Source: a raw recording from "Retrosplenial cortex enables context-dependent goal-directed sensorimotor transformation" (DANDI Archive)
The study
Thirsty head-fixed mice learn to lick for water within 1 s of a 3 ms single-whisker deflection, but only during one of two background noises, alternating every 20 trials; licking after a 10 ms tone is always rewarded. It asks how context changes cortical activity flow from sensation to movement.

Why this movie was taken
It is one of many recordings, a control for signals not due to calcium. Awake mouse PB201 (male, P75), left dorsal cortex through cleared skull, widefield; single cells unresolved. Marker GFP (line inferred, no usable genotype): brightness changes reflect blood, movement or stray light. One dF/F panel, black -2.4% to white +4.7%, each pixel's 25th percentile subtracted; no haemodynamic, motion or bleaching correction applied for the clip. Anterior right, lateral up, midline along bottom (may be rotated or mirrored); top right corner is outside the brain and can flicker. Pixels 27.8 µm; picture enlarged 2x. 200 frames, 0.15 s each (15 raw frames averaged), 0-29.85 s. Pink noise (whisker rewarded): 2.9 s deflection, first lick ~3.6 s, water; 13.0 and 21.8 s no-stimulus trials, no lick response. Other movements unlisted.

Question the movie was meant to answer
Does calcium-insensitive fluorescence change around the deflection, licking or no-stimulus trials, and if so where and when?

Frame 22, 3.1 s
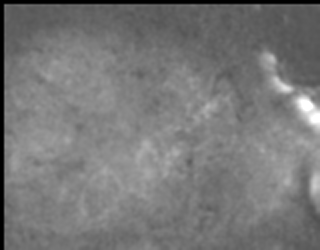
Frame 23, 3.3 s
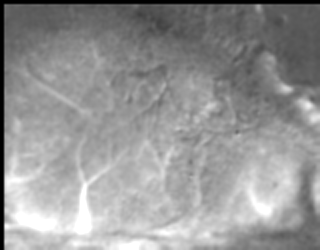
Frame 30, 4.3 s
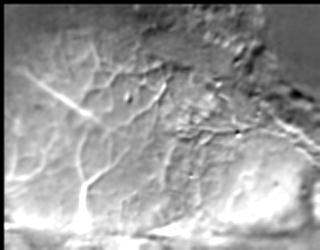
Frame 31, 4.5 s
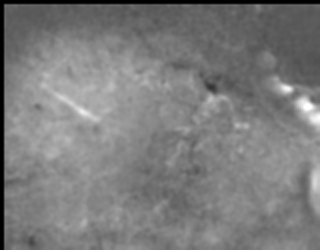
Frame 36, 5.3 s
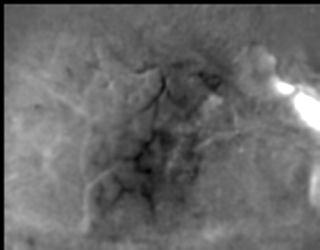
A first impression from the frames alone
Quiet-state one-frame brightenings of the arterial tree, with fast onset and slower recovery. Seen: at about 1.5, 14.4, 17.0, 21.6, 24.0, 27.0 and 27.9 s the lateral arteries and most cortex brighten within one 0.15 s frame by about 0.5-1%. Where the return was followed (17.0, 21.6, 27.0, 27.9 s) it takes about 0.5-0.8 s. The pattern repeats with fixed vessel positions, no clear dark partners and no bright medial veins. All seven fall in quiet stretches; none was noted during apparent movement or the first hyperaemia. Known: smooth muscle cannot constrict arterioles this fast, while haemoglobin loss brightens GFP. Inferred: a brief fall in arterial blood volume, for example a skipped or delayed heartbeat or a sigh during high vagal tone. If so, single cardiac or respiratory irregularities add cortex-wide transients about as large as a weak calcium response.

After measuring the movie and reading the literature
Sudden artery-weighted brightenings in a quiet mouse
In one recording of a quiet mouse whose brain marker cannot sense nerve activity, the cortical surface brightened seven times within about 0.15 s, most strongly along arteries, and five times faded within 0.6 s, as could happen if a pause of the heart or a breath briefly drained the arteries.

The cause is untested: no ECG, breathing or raw-frame pulse was available, and the full event shape was seen in one movie only. What is seen is narrower and solid.

The cortex of this mouse carries a green protein that does not sense calcium, so brightness should mostly follow the blood above it. In 20.2 s of quiet it jumps upward seven times by 0.69-1.23% in one 0.15 s frame, and never downward by a comparable amount. Five of seven rises are mostly gone after 0.6 s; those at 14.4 and 24.0 s persist. Arteries gain most, then tissue, then medial veins. When the artery mask is made from the other events, six of seven still show a greater arterial excess than any other quiet frame; 14.4 s does not. The tissue-free corner is flat, and the relief that marks true movement is absent at all seven. Absence during movement cannot be judged.

Several results weaken the idea of a special event. Other quiet fluctuations share the same map (r=0.90), and the number of steps in the longest quiet stretch is not beyond surrogate noise (p=0.12). The skew is beyond it, but that stretch was chosen because it holds events. What sets the steps apart is thus their sharp, one-sided timing, not their place.

Arterioles cannot constrict this fast (established knowledge), so a passive loss of arterial blood during a pressure dip is the likeliest account (inference). Dropping one or two beats from a simple leaky reservoir reproduces the mean rise and decay with a 0.45 s constant chosen to fit. This shows that a cardiac pause suffices, not that it occurred. A sigh, a small twitch with a pressure reflex, or the tail of ordinary fluctuations remain.

Replication: none of the three other GFP movies has a quiet step with recovery. The same mouse has one step with a matching arterial pattern, cut off by movement signals. One GCaMP movie has a recovering step, with a different map that may be neural.

Data handling: averaging 15 raw frames sharpens the apparent onset to one frame and hides the pulse, but simulated aliasing is at most a tenth of the peak. Subtracting a fixed percentile per pixel cannot create a time step. The 30 s excerpt may overstate how often the events occur.

The source paper shows trial-averaged GFP controls and its text does not mention blood or heart. The nearest opened work reports about 1% GFP changes from blood at locomotion onset; sinus pauses are known in mice. What is left as new is the spontaneous, fast, artery-weighted form in quiet, with a cardiac cause at somewhat below even odds.

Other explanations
1. Sigh or deep breath lowering arterial pressure: for, irregular and vascular; against, onset is sharp for a breath of several tenths of a second. Untested. About 20%.
2. Small unrecorded twitch or microarousal with a pressure reflex: for, behaviour is unlisted; against, no motion relief at 7 of 7. About 12%.
3. Large excursions of ordinary blood-volume fluctuation, with no discrete event: for, same map as the main quiet mode (r=0.90) and step counts within surrogates; against, 7 rises to 0 falls and skew beyond all 5000 surrogates. About 13%.
4. Active arteriolar constriction: for, arterial pattern and the slow recoveries at 14.4 and 24.0 s; against, smooth muscle is slower than 0.15 s (established knowledge). About 6%.
5. Brain motion or focus: lateral motion argued against by; a small focus change is less well tested. About 4%.
6. Aliasing of a regular pulse: model aliasing is at most about 0.1 of the peak and periodic. About 3%.
7. Light or camera step: corner flat and arteries exceed neighbours. About 2%.

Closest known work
Nearest: PMC12119086 (opened in part). GFP in mouse cortex, two-photon; about 1% apparent change at locomotion onset, attributed to blood occlusion. Same: calcium-insensitive marker, size, blood as the cause. Differs: aligned to behaviour or stimuli and averaged. Left as new: spontaneous, one-frame, artery-weighted rises in quiet.
PMC12949162 (opened, passages): mouse ECG; sinus pauses and AV blocks counted after isoprenaline in control and diseased mice. Same: the proposed cardiac event. Differs: no brain imaging, drug challenge.
PMC7641277 (search result only): sinus pauses and enhanced vagal response in an HCN4 mutant mouse; no brain imaging.
PMC7758068 (search result only): blood volume and arousal state in head-fixed mice, including sleep; single fast events not mentioned in the abstract.

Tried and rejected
Light flicker, lateral motion and pulse aliasing were tested and made unlikely. Veins leading: the vein peak is at the same frame as the artery peak in 3 of 7 and later in 4 of 7, never earlier, so a clean one-frame vein delay is not claimed. Step counts against surrogates came out against a special process; skew came out for it. Avoidance of movement was not accepted, being masked. Steps do not follow trials consistently: 14.4 s is 1.4 s after one no-stimulus trial, 21.6 s is 0.2 s before the other. Checks were script errors without results, repeated as 11 and 31. Ten searches found no report of single-beat transients in cortical widefield fluorescence, but many cardiac hits were clinical case reports, so absence in print is weakly tested.

